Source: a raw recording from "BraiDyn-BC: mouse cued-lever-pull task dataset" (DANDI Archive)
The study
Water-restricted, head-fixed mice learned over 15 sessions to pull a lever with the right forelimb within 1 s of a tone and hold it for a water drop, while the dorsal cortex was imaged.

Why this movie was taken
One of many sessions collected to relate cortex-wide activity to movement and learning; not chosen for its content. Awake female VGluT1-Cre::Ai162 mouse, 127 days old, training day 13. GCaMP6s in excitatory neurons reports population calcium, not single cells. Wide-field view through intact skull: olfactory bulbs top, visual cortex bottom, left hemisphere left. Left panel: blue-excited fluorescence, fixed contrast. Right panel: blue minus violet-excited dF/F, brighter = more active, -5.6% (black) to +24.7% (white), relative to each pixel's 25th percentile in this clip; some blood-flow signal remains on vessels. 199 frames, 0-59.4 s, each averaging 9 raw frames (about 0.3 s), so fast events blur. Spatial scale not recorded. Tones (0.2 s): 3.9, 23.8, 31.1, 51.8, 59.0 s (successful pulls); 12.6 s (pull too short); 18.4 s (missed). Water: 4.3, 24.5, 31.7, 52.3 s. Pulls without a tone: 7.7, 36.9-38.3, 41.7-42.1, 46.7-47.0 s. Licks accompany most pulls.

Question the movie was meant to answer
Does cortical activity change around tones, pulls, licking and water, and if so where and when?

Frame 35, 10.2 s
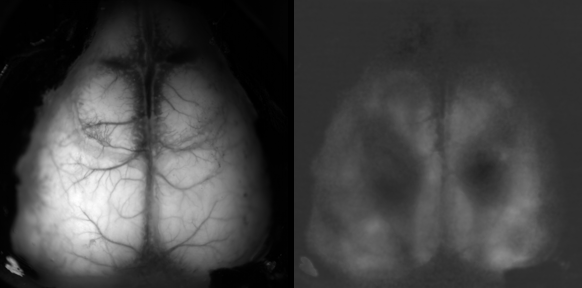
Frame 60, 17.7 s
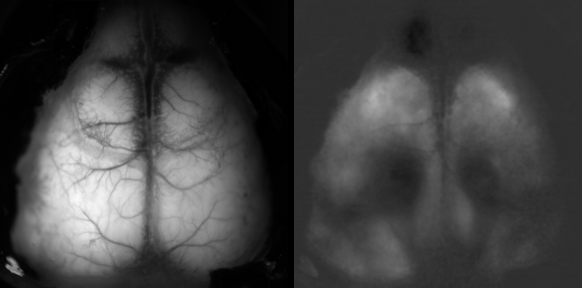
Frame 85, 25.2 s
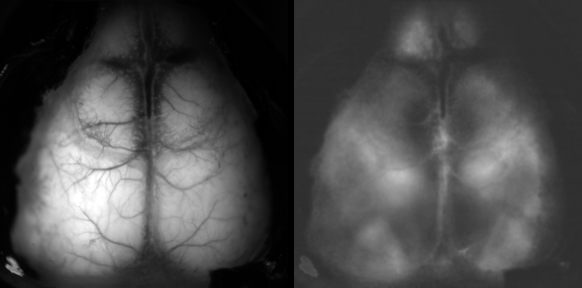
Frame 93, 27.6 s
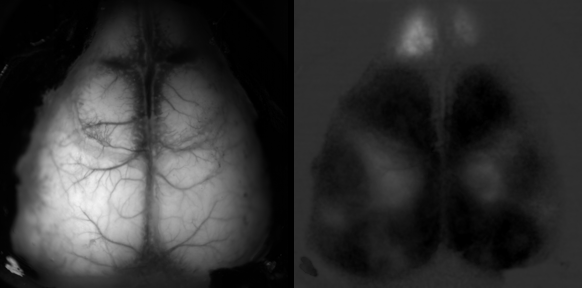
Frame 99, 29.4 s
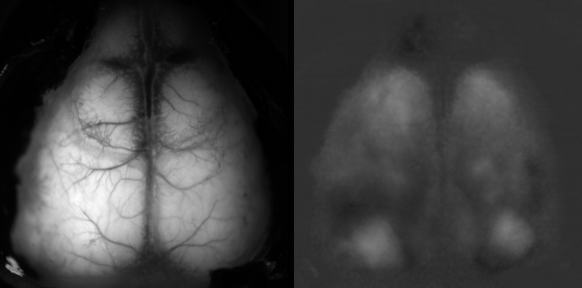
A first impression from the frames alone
Nearly every cortex-wide low is followed by a visual burst, as if visual cortex rebounds from silence. Seen (frames plus notes): lows at 9.0, 16.8, 28.2, 35.7, 44.7, 48.0 and 56.4 s are followed within about 0.3-2.4 s by visual activity that reaches or approaches the top of the range (9.9-10.8, 18.6-19.2, 29.7, 36.3, 45.3, 48.6, 57.3 s). The low near 39.6 s is the exception and yields only small foci at 40.5 s. Known: synchronous silence in cortex can be followed by rebound firing through recurrent excitation and thalamic rebound. Inference: the bursts that look untriggered may be timed by the end of movement and the low that follows, with tone or water irrelevant. The notes treat the lows and bursts as separate states and do not state this coupling. With eleven bursts in a minute, some adjacency is expected by chance, and bursts at 21.9, 34.5, 43.5 and 58.8 s have no deep low just before them.

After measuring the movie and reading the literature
Cortex-wide dips are rarely followed by visual bursts
In this one-minute recording of a mouse's brain surface most cortex-wide dips in activity were soon followed by a burst in visual cortex, but about as often as chance would give, and in five other recordings only 7 of 35 dips were (about 3 expected by chance), so a rebound from silence is not shown.

The deciding tests came out against the rebound idea. In this clip 6 of 9 automatically found cortex-wide lows are followed by a visual burst within 2.4 s, but pause moments matched for time since the last pull and time to the next give 5.3 (p=0.45), and shuffling gives 4.6 (p=0.27). In none of five other movies is nearly every low followed: 7 of 35 within 1.5 s.

What is seen is sound. Non-visual cortex dips to between -1.6 and -4.5% about eight times, and visual cortex bursts eleven times to 9-19%. Movement of the image is at most 0.2 px, no frame repeats, and the dips are visible without violet subtraction. The reader's own list does beat shuffling at 2.4 s (7/8 against 4.3, p=0.008), but not at 0.6-1.5 s. The four deepest lows are all followed, against about 1.5 expected; four events in the discovery clip are a lead only.

Pooling the other movies leaves a weak excess: 7/35 against 2.8 (p=0.004), robust to leaving out any one movie at 1.5 s. It shrinks to 8/35 against 4.1 with matched moments and is not significant at 0.9-2.4 s (9/35 against 6.1, p=0.12). Bursts do not precede lows above chance. All p values are uncorrected.

A rebound should grow with depth. It does not here (n=6), though one other movie shows it (n=9). Pooled replicates show no deep-versus-shallow difference (5/16 against 4/21). Frontal events also follow lows (5/35 against 2.1). The next event after a replicate low is a pull in 27 of 35 cases.

Processing could have made part of the pattern. Bursts are chosen for a steep rise, so their foot tends to count as a low; frames 122 and 152 show bursts spreading into frontal and midline cortex, inside the low signal. Each frame averages 0.3 s, GCaMP6s is slow, the zero is each pixel's 25th percentile, and blood signal is not fully removed. Each clip is one minute of a 30-minute session.

The best account is a still animal whose cortex both dips and bursts between movements, close together partly by selection. That is inference; bursts in the other movies are not confined to pauses (12 of 20 pull-free). The nearest paper opened, PMC12021030, describes multi-second cycles in stationary mice but not this order. The source passages read do not mention it.

To settle it: all 364 sessions at full frame rate with violet separate, testing burst hazard after lows matched for movement and pupil. Silence and thalamic cause need electrical recordings.

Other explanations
1. A weak true sequence, a low raising burst chance in the next 1.5 s (about 25%). FOR: pooled others 7/35 against 2.8; matched 8/35 against 4.1 (8 because bursts outside pull-free frames count there); no excess in reversed time. Somatosensory lows, an area dark during bursts: 10/46 against 3.2. AGAINST: not above chance in this clip; absent at 0.9-2.4 s; some blue settings are null (3/35 against 2.2 at 0.9 s; 3/20 against 2.5 below -2% at 2.4 s). One-way order is also what trough-picking predicts.

2. Rebound from cortical silence (about 10%). FOR: 4/4 at the deepest lows here; the depth relation in other2. AGAINST: no depth relation here, no deep-versus-shallow difference in replicates, 28 of 35 replicate lows without a burst by 1.5 s, frontal rises too. Low population calcium is not demonstrated silence. Needed and not runnable here: full frame rate, separate violet channel, laminar and thalamic recording.

3. Blood signal or subtraction making the lows (about 5%). AGAINST: present in blue alone, some last about 0.6 s. Blue also carries blood absorption, so not excluded.

4. Locked to movement end or task events (about 5%). Bursts come 1.4-8.0 s after pull end and 0.8-17.5 s after a tone here, too scattered for one locked response. One burst at 19.2 s follows a missed tone by 0.8 s.

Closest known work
Nearest: PMC12021030 (opened at selected passages). Same: stationary mice run through quasi-periodic forebrain cycles every 3-10 s, abolished by locomotion. Differs: spikes and pupil, no cortex-wide low followed by a visual burst.

PMC12894671 (opened at passages). Same: spontaneous short bouts in visual cortex with retrosplenial activity, awake wide-field imaging. Differs: voltage, 5 Hz, median 0.54 s; no preceding global low in passages read. Our 0.3 s frames cannot test 5 Hz.

PMC8152899 (opened at passages). Same: quiet wake with 3-6 Hz V1 fluctuations and hyperpolarised, bursting thalamic cells. Differs: electrophysiology, no global lows.

PMC10120783 (opened at passages). Same: wide-field calcium below rest on stopping motorised walking. Differs: spontaneous stopping does not show it.

PMC6476345 (opened at passages). Rat laminar recordings; two patterns alternate in synchronised states.

Abstracts only: PMC10328504, electrically evoked 120 ms off period then rebound in awake mice; PMC12369306, optogenetic rebound in anaesthetised V1.

Left as new: only a possible weak low-to-burst ordering, seen in pooled data and not established. Ten open-access searches found no paper reporting it.

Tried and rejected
Whole-clip shuffles: too lenient, because bursts here avoid pulls; replaced by pull-free shifts and by matched moments. Depth-size rho over all minima (-0.73 here; -0.79 and -0.55 in other4 and other2, 0.26, 0.03 and -0.21 in the rest): shallow minima here ran into pulls, so the pull-free test is used. Cross-correlation of non-visual level with visual excess: inconsistent between movies. Level before bursts: others at the 28th-31st percentile of quiet frames 0.9-1.2 s before the peak, this clip 39th-42nd, and blue 45th-48th here. Time since pull end in a check had a coding error; corrected in a check (median 2.2 s lows, 3.1 s bursts, 2.6 s all pull-free frames). Motion, clipping, repeated frames: rejected.

